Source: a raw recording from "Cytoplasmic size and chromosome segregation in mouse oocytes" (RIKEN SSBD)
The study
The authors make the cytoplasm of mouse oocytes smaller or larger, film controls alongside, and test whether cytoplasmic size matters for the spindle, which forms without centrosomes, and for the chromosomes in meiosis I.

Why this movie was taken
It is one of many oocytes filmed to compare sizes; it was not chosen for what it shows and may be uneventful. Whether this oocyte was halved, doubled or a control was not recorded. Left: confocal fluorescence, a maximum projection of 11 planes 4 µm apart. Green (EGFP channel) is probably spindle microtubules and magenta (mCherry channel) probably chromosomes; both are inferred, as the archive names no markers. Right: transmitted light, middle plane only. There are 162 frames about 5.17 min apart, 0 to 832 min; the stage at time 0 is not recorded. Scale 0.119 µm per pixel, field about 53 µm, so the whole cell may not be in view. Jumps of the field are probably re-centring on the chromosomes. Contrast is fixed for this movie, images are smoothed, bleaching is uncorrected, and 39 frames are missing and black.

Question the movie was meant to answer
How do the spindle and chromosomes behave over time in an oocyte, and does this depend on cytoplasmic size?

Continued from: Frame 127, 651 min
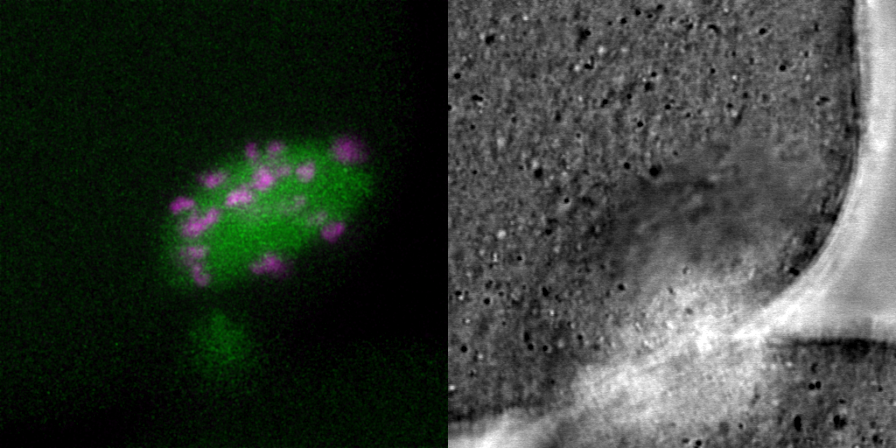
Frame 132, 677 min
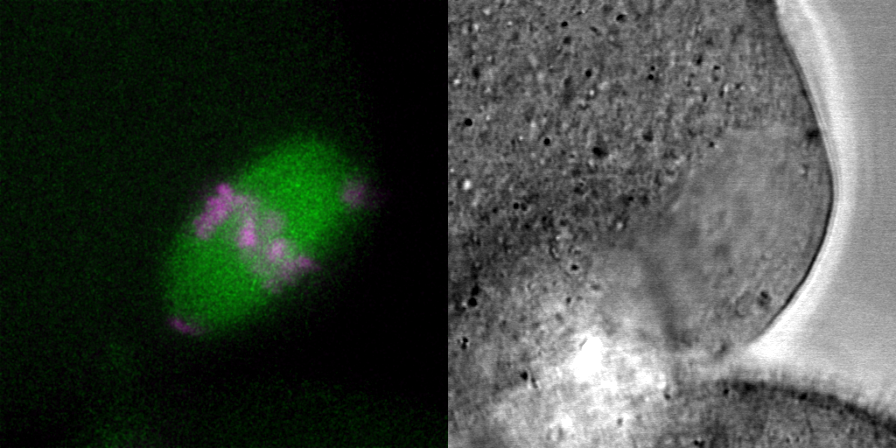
The oocyte has congressed most of its retained chromosomes into a metaphase II-like plate within 26 min, far faster than it did in meiosis I. They converge progressively from 661 min, form a broad belt by 672 min, and lie in a band about 5 µm deep across a smooth, ovoid spindle about 28 µm long by 677 min. Chromokinesins and maturing kinetochore attachments probably drive this, aided by already condensed chromosomes.

One chromosome near the cortical pole moves inward and joins the rest, but another stays just beyond that pole and a small one persists at the opposite tip. These are probably mono-oriented dyads or prematurely separated chromatids, and would threaten segregation if uncorrected.

The spindle now fills a granule-free region beneath a smooth cortical bulge, perhaps a chromatin-induced actin cap or simple crowding. A faint strand toward the polar body shows at 656 and 667 min, so a microtubule link outlasts the narrowing of the neck; it and the outer microtubules have nearly vanished by 677 min.

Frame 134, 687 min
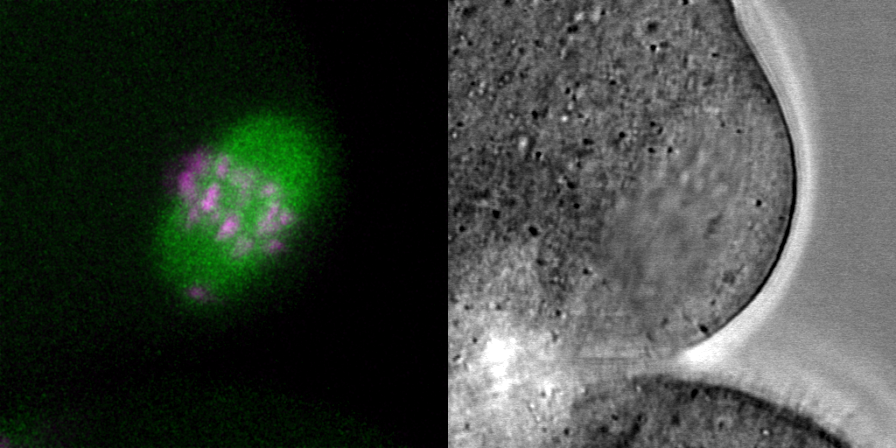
The oocyte is holding its meiosis II spindle with most chromosomes still near the equator. The band has loosened from about 5 to 8 µm deep, and it now resolves into a dozen or more separate condensed bodies. This probably reflects a plate tipping toward the viewer more than chromosomes dispersing. The spindle shortens in projection from about 28 to 25 µm while the chromosomes form an oval patch, as expected if a disc-shaped plate is seen obliquely. Real oscillation on immature kinetochore attachments could contribute.

The chromosome beyond the cortical pole is no longer visible: it may have congressed, or be hidden by the tilt. The one at the opposite tip persists about 11–12 µm from the plate, consistent with lasting mono-orientation or a lone chromatid. Chromosomes are not moving apart as two sets, so this is not anaphase II. The smooth cortical bulge over the spindle remains.

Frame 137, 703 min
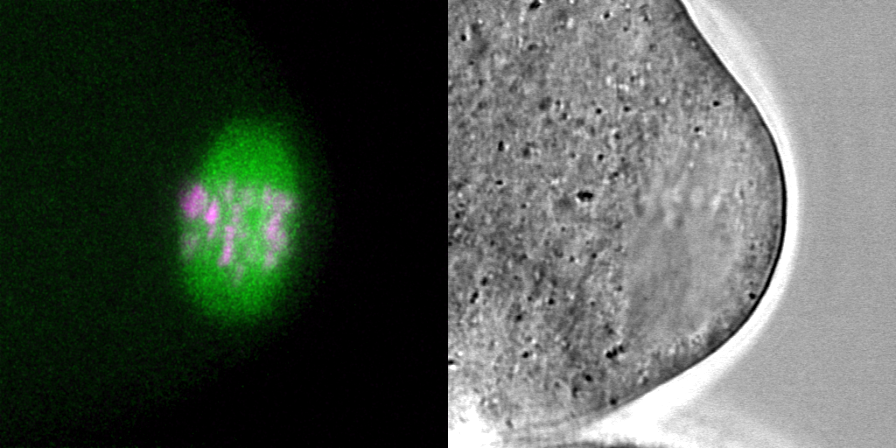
The oocyte is recovering its last obvious straggler. The chromosome left near the inner spindle tip draws steadily toward the others over two or three intervals, from about 12 µm to 6-7 µm from the equator, and is no longer distinct near the pole. The spindle shortens by less than a tenth in projection, so tilt alone cannot explain this. It probably gained an attachment to the opposite pole, or chromokinesins carried it in, so my 687 min reading of lasting mono-orientation or a lone chromatid is weakened.

Even so, no tight plate has formed. The chromosomes occupy about 10 µm along a 24-25 µm spindle, several as short rods along its axis, and microtubules show through the middle. An oblique view of a ring-like plate fits, but incomplete alignment is also possible. A bright clump persists on the flank away from the cortex.

The spindle turns roughly 30° to lie nearly parallel to the bulging cortex, as is typical of metaphase II, though whole-oocyte rolling may contribute. Nothing suggests anaphase II.

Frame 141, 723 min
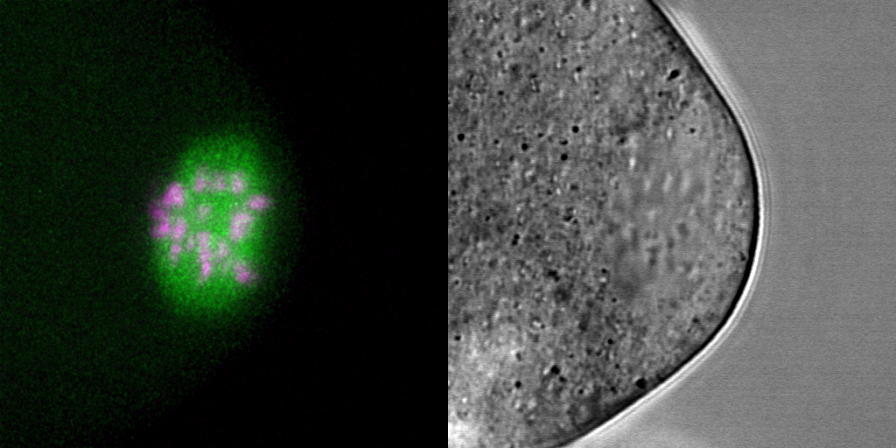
The oocyte is most likely holding a metaphase II plate that has tipped further toward the viewer, rather than scattering its chromosomes. They spread along the spindle axis from about 10-11 to 14 µm, mainly after 708 min. By 723 min they form a broad oval of small condensed bodies, most around its rim and a few faint ones over the microtubules in the middle. The spindle meanwhile shortens in projection from about 24 to 22 µm at nearly constant width. A plate about 14 µm across on a spindle still truly 28–30 µm long would give roughly these dimensions if tilted about 45–50°, so the incomplete alignment I considered at 703 min is now less needed. Uneven congression could still contribute, and one body lies slightly apart on the cortical flank.

The bright clump on the inner flank resolves into several bodies, so it was probably overlapping chromosomes. Chromosomes on both flanks close the gap between the upper and lower arcs, arguing against two separating sets and anaphase II. The spindle stays beneath the bulging cortex, consistent with metaphase II arrest, known to be maintained by Emi2 until fertilization.

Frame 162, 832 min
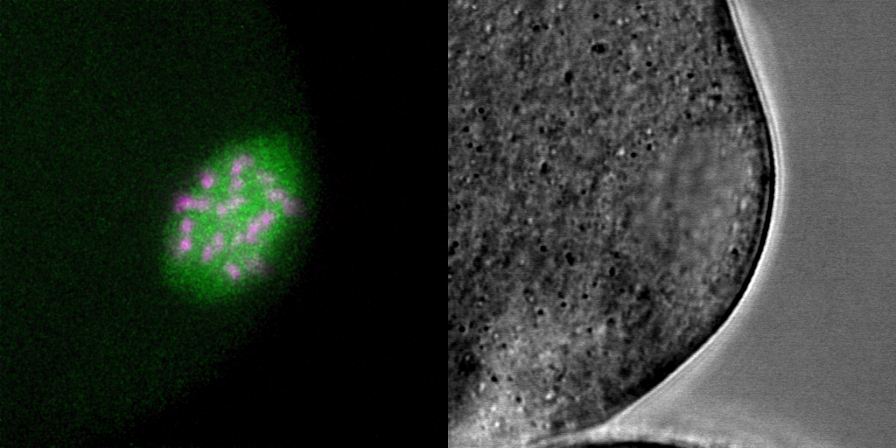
The oocyte keeps a meiosis II spindle beneath its bulging cortex for almost two more hours without starting anaphase II. Metaphase II arrest, in which Emi2 restrains the APC/C, is the likeliest explanation, and the plate is probably being seen obliquely. By 760 min about twenty small condensed bodies, close to the twenty chromosomes expected, cover the middle as well as the edge of the array, and they stay spread over about 15 µm of a 20–22 µm spindle of constant width. A filled plate tipped by roughly 50–55° on a spindle still 28–30 µm long gives these dimensions, and the chromosomes appear as round dots rather than the axial rods of 703 min, as they would nearer end-on. Thick or incomplete alignment could add to it but is not needed.

Chromosomes on the inner flank stick out beyond the dense microtubules at 796–816 min and lie closer in by 832 min, so attachments may still be adjusting. The spindle rocks, turning about 30° after 816 min, perhaps through rolling. About 11 h after breakdown, this oocyte has completed a first chromosome separation and built a second spindle. Chromosome-count accuracy is unknown, and one cell of unrecorded treatment cannot show whether size mattered.

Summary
The oocyte segregates chromosomes with a spindle built without centrosomes, in which chromatin and organizing centres probably promote microtubule growth and motors shape the array. Its germinal vesicle persisted to 165 min and was gone by 176 min. Microtubules then grew into a spindle about 36 µm long by 269 min, while bivalents remained scattered. Some became axial rods by 305–346 min, probably as they bioriented. The oocyte's outline around the spindle narrowed to about 52 µm by 377 min, probably because the spindle moved toward the cortex along the viewing direction. Congression was uneven, with displaced chromosomes at 398–429 min, but the plate was tight by 506 min and unsplit at 522 min. Anaphase I began before 553 min, about 6 h after breakdown, with one pair of homologues trailing. Two cortical lobes formed; the inner one apparently retracted, and the outer became a presumed polar body while the midzone narrowed to a thread by 641 min. Without a visible interphase, the oocyte had a second spindle by 651 min and gathered most chromosomes near its equator by 677 min. It held them there to 832 min without anaphase II, probably in metaphase II arrest.

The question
The movie partly answers the question. It shows behaviour over time well: the spindle elongates before bivalents align (269–346 min), misplaced chromosomes return (377–506 min), two sets separate (553–574 min), and the retained chromosomes enter a second spindle (651–677 min). It cannot show whether cytoplasmic size matters, because this is one oocyte of unrecorded treatment. Its diameter was at least 70 µm around the nucleus, which argues against halving but cannot separate a control from a doubled cell; the narrower outlines around the spindle probably cut a cap of the cell. Segregation accuracy is also unknown: anaphase onset was not filmed, chromosomes overlap, and the outer set faded. Comparison needs measured volumes and many halved, doubled and control oocytes.

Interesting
1. The oocyte bulged around both chromosome sets at 553–574 min, then apparently lost the inner lobe by 584 min. Both poles may signal to a nearby cortex, with contractility selecting one protrusion, as described for mouse meiosis II (PMC8448345). Paired lobes also appear in another oocyte of this set, so this is probably not peculiar to one cell. Confidence is moderate, as one plane may miss a cleft. Membrane and actin imaging in three dimensions, with Ran or myosin perturbation, would test this.

2. The retained anaphase microtubules rounded at 641 min and became an elongated array across the old axis by 651 min, suggesting reuse for meiosis II. I am fairly sure of rapid reassembly, less of reuse or true reorientation. Photoactivated tubulin and faster volumetric imaging would distinguish old polymer from new growth.

3. The second plate looked tight at 677 min but broad from 687 to 832 min. Spindle length and chromosome spread change together as expected of a plate tipping by about 50°, so tilt is the best explanation and confidence in a real alignment defect is low. Three-dimensional kinetochore tracking, cold-stable microtubule staining and chromosome counts would decide.

